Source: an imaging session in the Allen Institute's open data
# A motor cortex neuron that stays quiet when it is needed

A thirsty mouse could earn water by activating one neuron in its motor cortex. The neuron looked ideal for the job. While the mouse rested, it burst every few seconds and stayed above the required level three quarters of the time. Had it simply carried on, the mouse would have won nearly every trial.

Instead, the cell's activity broke into long bouts and long silences. Trials could begin only when it was quiet, and once a trial was under way it seldom burst. It often came back to life a few seconds after the trial ended, when its firing earned nothing and held up the next one. The mouse won 29 of 75 trials and never improved.

The neighbouring cells suggest why. Some were most active at rest and others during trials, and the chosen cell leaned towards the resting set. Other cells followed each step of the approaching water spout, carried the last outcome into the next trial, and distinguished a near miss from a distant one. The circuit was well informed about the task, but that information did little to drive the one cell that mattered.

## The circuit and the task

The cells lie 125 micrometres below the surface of primary motor cortex, in upper layer 2/3. Excitatory neurons in this layer combine input from sensory cortex, thalamus and other frontal areas, and pass it to the deeper neurons that send commands out of the cortex. In this nine-month-old female, excitatory neurons made the calcium indicator GCaMP6s, which brightens when a cell fires. Twenty-two hand-picked cells were followed at about 19 images per second, through nearly four minutes of rest and 27 minutes of task. Activity is given as percent brightening above a cell's quiet baseline, so 100% means twice as bright. Differences are given in percentage points.

One cell, the conditioned neuron, controlled a motorised spout. Each trial began with the spout pulling back and a tone sounding. The spout then had ten seconds to make about eleven steps, some six millimetres, towards the mouth. It crept forward by one step every 1.4 seconds even when the neuron was silent, and sped up when the neuron brightened past a threshold, chosen during the rest period. The cell therefore had to supply only about four extra steps, which one good burst could do.

A new trial could begin only after the neuron had stayed below threshold for half a second. The protocol also scheduled one to ten seconds of blue light, starting at each timeout or about two seconds after the water. This was listed as photostimulation, but its target is not recorded.

Mice usually learn this kind of task within minutes. Across many sessions, Daie and colleagues (2026, bioRxiv preprint) found that the conditioned neuron's activity roughly doubled by the fortieth trial while most of its neighbours changed little. This session is an example of failure.

## What the cells did

### 1. The conditioned neuron seldom burst during trials

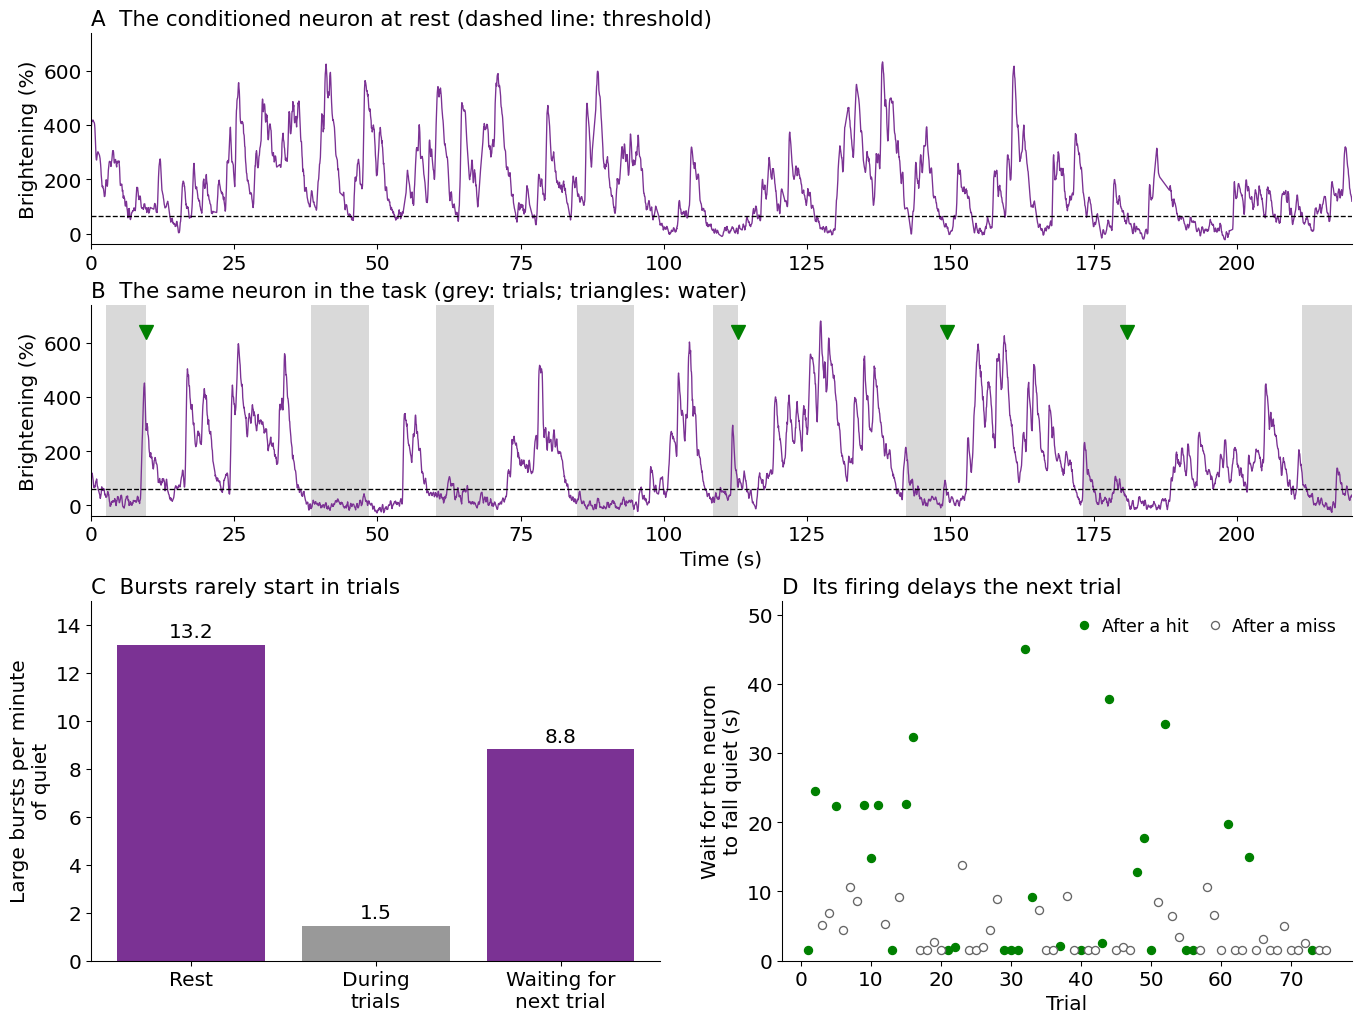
The conditioned neuron was above threshold for 76% of the rest period but only 13% of trial time. Trials filled 40% of the session and contained under 5% of the cell's above-threshold signal.

The rules alone can produce such figures, because trials start only when the cell is quiet and end soon after it fires strongly. The same bouts and silences, shuffled in time and run through the rules, give 15% of trial time and 6% of the signal. A fairer measure is how readily the cell, once quiet, launches a large burst, reaching about three times its baseline brightness. It did so 13.2 times per quiet minute at rest, 8.8 times while the mouse waited for the next trial, and 1.5 times during trials. Bursts were thus about six times less likely in a trial than in the wait, with a plausible range of three to eleven, whereas shuffled activity typically gives less than two. Against the whole gap between trials, including drinking and the light period, they were three times less likely.

The threshold was not the obstacle. The cell's resting activity, replayed through the same rules with the same quiet start, wins all twelve trials that fit into the rest period, typically in under four seconds. The real hits took a median of 6.5 seconds.

Practice did not help. Successive blocks of 25 trials yielded 11, 12 and 6 hits, and the neuron's average activity in those trials was 45%, 43% and 35%. Neither decline is statistically secure, but there was no rise. The mouse still wanted the water, and licked within about 0.2 seconds of the spout's arrival on every hit.

The cell fired most when the mouse seemed still. Shifts of the brain, an indirect sign of body movement, were typically 0.3 micrometres from one second to the next at rest, 0.6 while the cell held up a trial, and 1.5 during trials. Between trials the cell averaged about 230% in the stillest moments and 70% in the most restless. Yet it stayed quiet even in the still moments of a trial. The likely explanation is that something about being in a trial, such as alertness or posture as well as movement, inhibits this cell or removes its usual drive.

### 2. The start of a trial exchanges one group of active cells for another

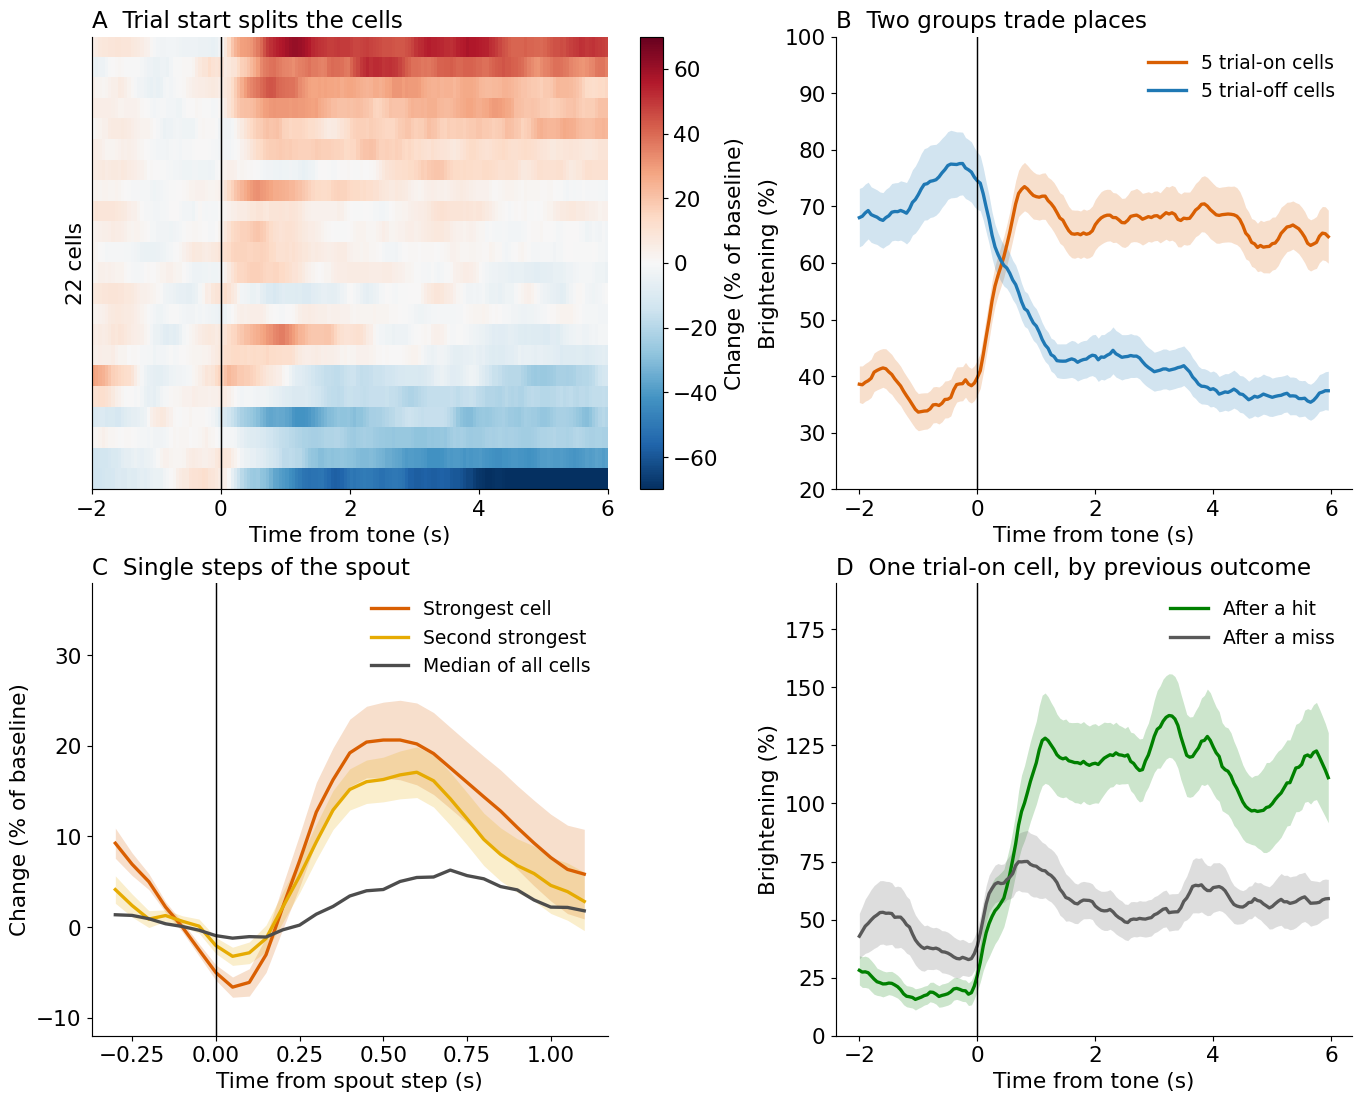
Eleven of the 22 cells brightened within about a second of the tone. Two to five seconds into the trial, five cells were still raised, by 31 points on average, and five were lowered, by 33 points (panels A and B). These can be called trial-on and trial-off cells. The pattern across cells was highly repeatable, with a correlation of 0.92 between alternate trials. When a trial timed out, all five trial-on cells subsided.

The division was already visible before the task. At rest the trial-off cells averaged 111% and the trial-on cells 30%. In trials the order reversed, to 43% and 68%. Four trial-off cells were among the six most active at rest. The fifth was no resting cell but the near-miss cell described below, still fading from the previous trial. The groups' resting correlation of −0.34 hints at alternation but is borderline.

The conditioned neuron was the second most active cell at rest, and it leaned towards the trial-off group. Its correlation with that group was 0.33 during the task and 0.18 at rest. These modest values indicate a loose family of cells. The four resting cells were not merely fading along with the conditioned neuron while the apparatus waited for it. They still dropped by 17 points on the 32 trials that began with no extra wait, though by 48 on the others.

Suppression of this kind has a precedent. In whisker motor cortex, about half of layer 2/3 neurons reduce their firing when whisking begins, and very few increase it (Sreenivasan and colleagues, 2016, Neuron). A reasonable guess here is that the tone and moving spout rouse the mouse, exciting the trial-on cells and recruiting local inhibitory neurons that quiet the rest. Inhibitory cells were not observed.

### 3. Single steps of the spout reach the circuit but do not recruit the conditioned neuron

Because the spout crept forward unaided, it delivered hundreds of small, well-separated stimuli that the conditioned neuron had not triggered. Across 278 such steps, nine cells responded reliably. The two strongest, both trial-on cells, brightened by about 20 and 18 points. They reached half their peak in 0.3 seconds and peaked at 0.5 to 0.6 seconds (panel C). The weaker responses were close to a small signal shared across cells, and some may come from surrounding axons and dendrites.

Each step moves the spout only about half a millimetre. The mouse may hear the motor or feel the movement with its whiskers, and the cells could reflect either that sensation or a twitch in reply. Either way, step-by-step feedback arrives in this layer, and it probably helps keep the trial-on cells active.

The conditioned neuron showed no response locked to the steps. It thus lacked positive feedback, in which each step would help to produce the next.

### 4. Drinking quiets most of the cells, and activity returns in stages

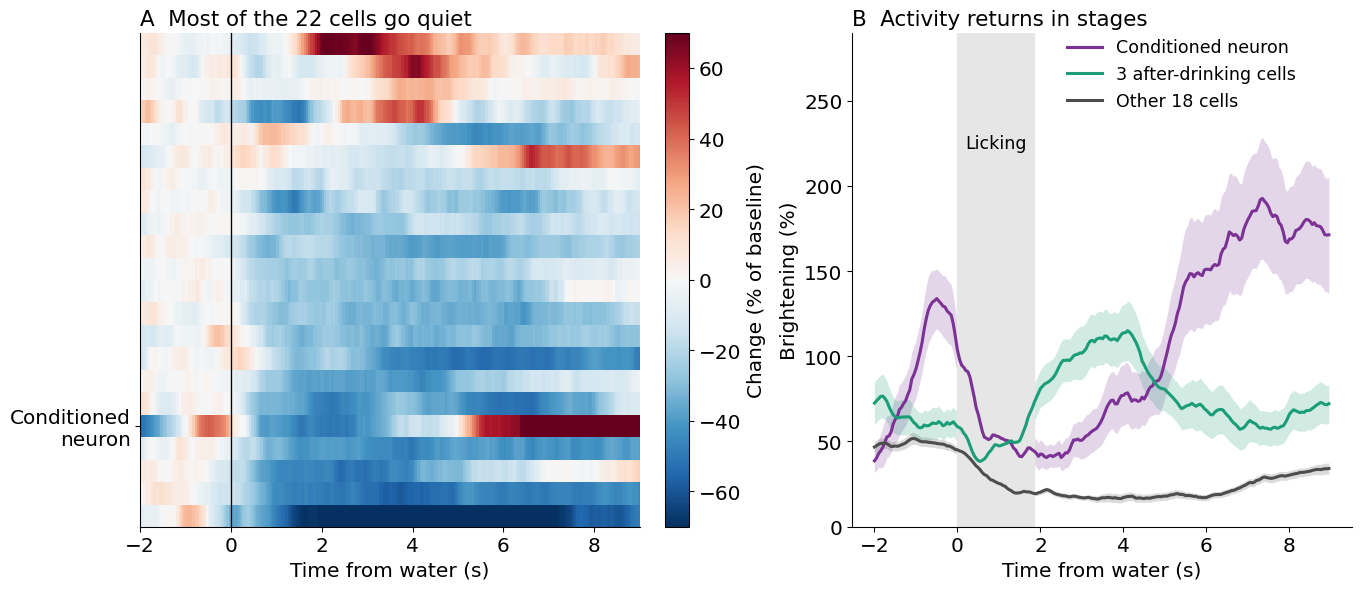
On reaching the water the mouse made about 16 licks, at eight per second, finishing in a median of 1.9 seconds. This vigorous movement came with a broad fall in activity. Fifteen of the 22 cells dropped significantly, including members of both groups, and the median cell went from 51% to 18%. After a timeout it barely changed, from 37% to 35%. Only one cell was clearly more active than its session average during licking. Most remained low for about six seconds, well beyond the last lick and into the light period.

Three cells broke the silence around or after the end of licking. One peaked about two seconds after the water and two at about four seconds. Each gave a large response on roughly half of the rewards. The conditioned neuron came later still, and no more reliably. Its average reached about 190% some seven seconds after the water, higher than the roughly 130% it reached while earning it.

Few of these cells therefore look like drivers of the tongue. The staged recovery may follow a routine in which the mouse drinks, then swallows or readjusts its body, and finally settles. That sequence is a guess.

### 5. Success was followed by the longest delays

Once the conditioned neuron restarted after a reward, it could keep bursting for tens of seconds, blocking the next trial. The wait that followed the light period could be as short as 1.5 seconds. Its median was 1.8 seconds after misses and 9.2 seconds after hits. It exceeded ten seconds after 14 of 29 hits but only 3 of 46 misses, and once lasted 45 seconds (first figure, panel D). In total the cell's untimely firing cost 7.4 minutes, or 28% of the session.

Reward was not needed to restart the cell. Large bursts followed 16 of the 29 hits, beginning a median of 5.6 seconds after the spout arrived, and 16 of the 46 misses, beginning 3.8 seconds after the timeout. The pause for drinking gave the cell about two seconds longer to restart after a hit, but the main difference was how long the firing went on. Once restarted, it lasted a median of 22 seconds after hits and 8 after misses. Restarts were most regular early on, and followed only one of the last eleven trials.

The cell does not seem to have been simply rebounding from the blue light. Three to four and a half seconds after the light's scheduled onset, it was about as active when the light was still on (126%) as when it had already ended (99%). No cell had a reliable response locked to the light's end. With no light-free trials, however, the light may have shaped any of the activity that followed a trial.

Daie and colleagues also saw lingering activity lengthen the gaps between trials as mice learned, by about a second on average. Here the delay was far larger and came without learning. One possibility is that a drink lets the animal settle more deeply into the state this cell prefers. Another is that reward briefly raises the excitability of a cell that has just fired.

### 6. Near misses and far misses leave the circuit in different states

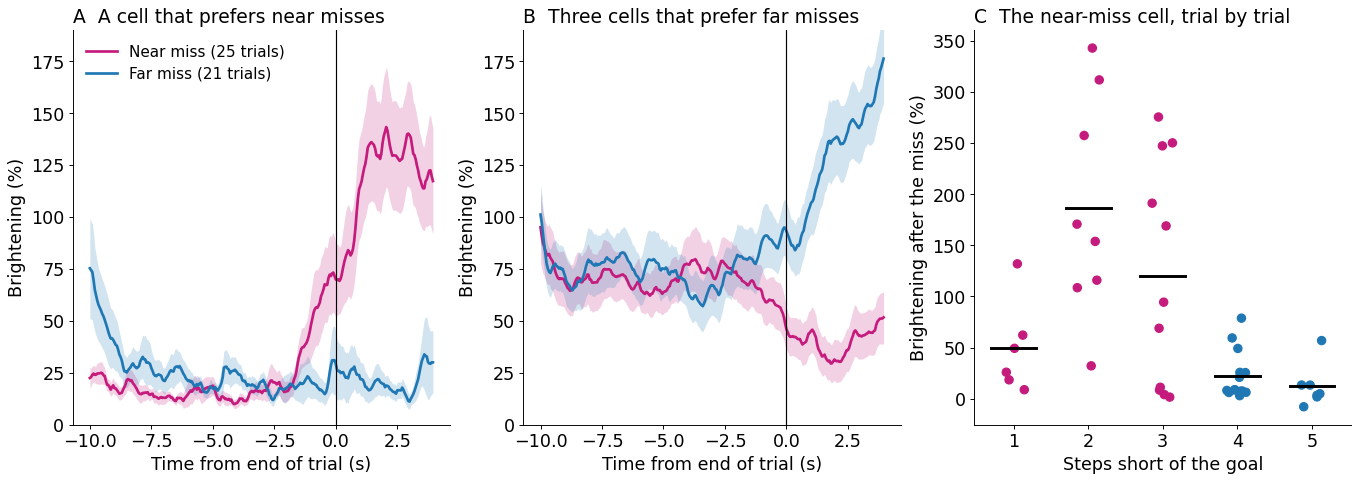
All 46 misses ended with light and no water, but the spout stopped at different distances. In 25 it was one to three steps short of the goal, and in 21 it was four or five steps short.

Five cells clearly distinguished these endings. In the few seconds after the timeout, one averaged 124% after near misses and 19% after far misses. A second showed a smaller preference in the same direction. Three others did the opposite, averaging 38% after near misses and 129% after far ones. Those three had behaved alike through most of both kinds of trial, and separated only around the end. The activity of the neighbours identified the kind of miss on 83% of held-out trials, where chance is about half. The conditioned neuron did not distinguish them.

The near-miss cell could be taken for a disappointment signal, but it also fired during ongoing trials, averaging 98% when the spout was two steps from the goal against about 20% when it was four or more away. And it seemed less active after the very closest misses, one step short, when the tongue could already touch the spout (panel C). It responded strongly after 13 of the 19 misses that ended two or three steps short, but after only one of the six closest, too few trials to be sure.

This cell thus prefers a spout that is almost within reach. Its activity went with shifts of the brain, which were nearly twice as large after near misses as after far ones, suggesting that the mouse was straining or reaching. The three far-miss cells, two of them trial-off cells, may mark the opposite choice of giving up and returning to rest. Layer 2/3 of motor cortex is known to carry signals of success and failure (Levy and colleagues, 2020, Neuron). Here a signal that looks like failure depends on where the target ends up, and probably on what the animal does about it.

### 7. A few cells carry the last outcome into the next trial

The previous outcome changed the next trial's activity, even though a median of 18 seconds separated a hit from the next tone. The strongest trial-on cell averaged 118% in trials that followed a hit and 56% in those that followed a miss, whether near or far (second figure, panel D). The strongest trial-off cell changed the other way. It began from the same level in both cases, 138%, but fell to 31% after a hit and only to 107% after a miss. Both differences held after allowing for the length of the gap and the time in the session. The trial-off cell, though, was intermediate after near misses, so it may follow how close the spout had come rather than the water. The other four trial-on cells barely differed, at 72% and 66%.

The effect passed the conditioned neuron by. It averaged 28% after hits and 30% after misses. The mouse won 45% of trials after a hit and 33% after a miss, a difference well within chance.

One guess is that reward renews the animal's engagement, so that the next tone moves a few cells more completely into their trial state. The spout also retreats farther after a hit, which could make the start of the trial a stronger stimulus. In keeping with fading engagement, the strongest trial-on cell declined from 98% to 62% between the first and last thirds of the session. It was the only cell with a secure trend.

If engagement suppressed the conditioned neuron in a graded way, the cell should have been quieter after hits, and it was not. It may already have been near its floor.

## What this session does and does not show

These are 22 selected cells in one mouse on one day, so the fractions are not a census of the layer. No pupil or body measurements were available, and arousal cannot be separated from movement. The groups of cells and the boundary between near and far misses were found in these same data.

Movement of the tissue is an unlikely source of the main effects. The brain typically lay about 1.5 micrometres from its usual position, far less than a cell's width, and its position accounted for 2% of the variation in the median cell and 21% in the worst case. The trial-start switch, the quiet during drinking and the near-miss difference all survived allowing for it, at reduced size. Most cells dimmed by about five points when the light period began, a small and perhaps optical effect. The conditioned neuron's baseline faded by about 14%, which may have made late trials harder but cannot explain its silence in early ones.

The session shows that a neuron's activity at rest can be a poor guide to what it will do in a task. This cell could produce far more activity than the task required, and did so between trials for most of the session. The broader suggestion, which one session cannot prove, is that learning to control a neuron is hard when the state an animal enters to pursue a reward is one in which that neuron rarely fires.

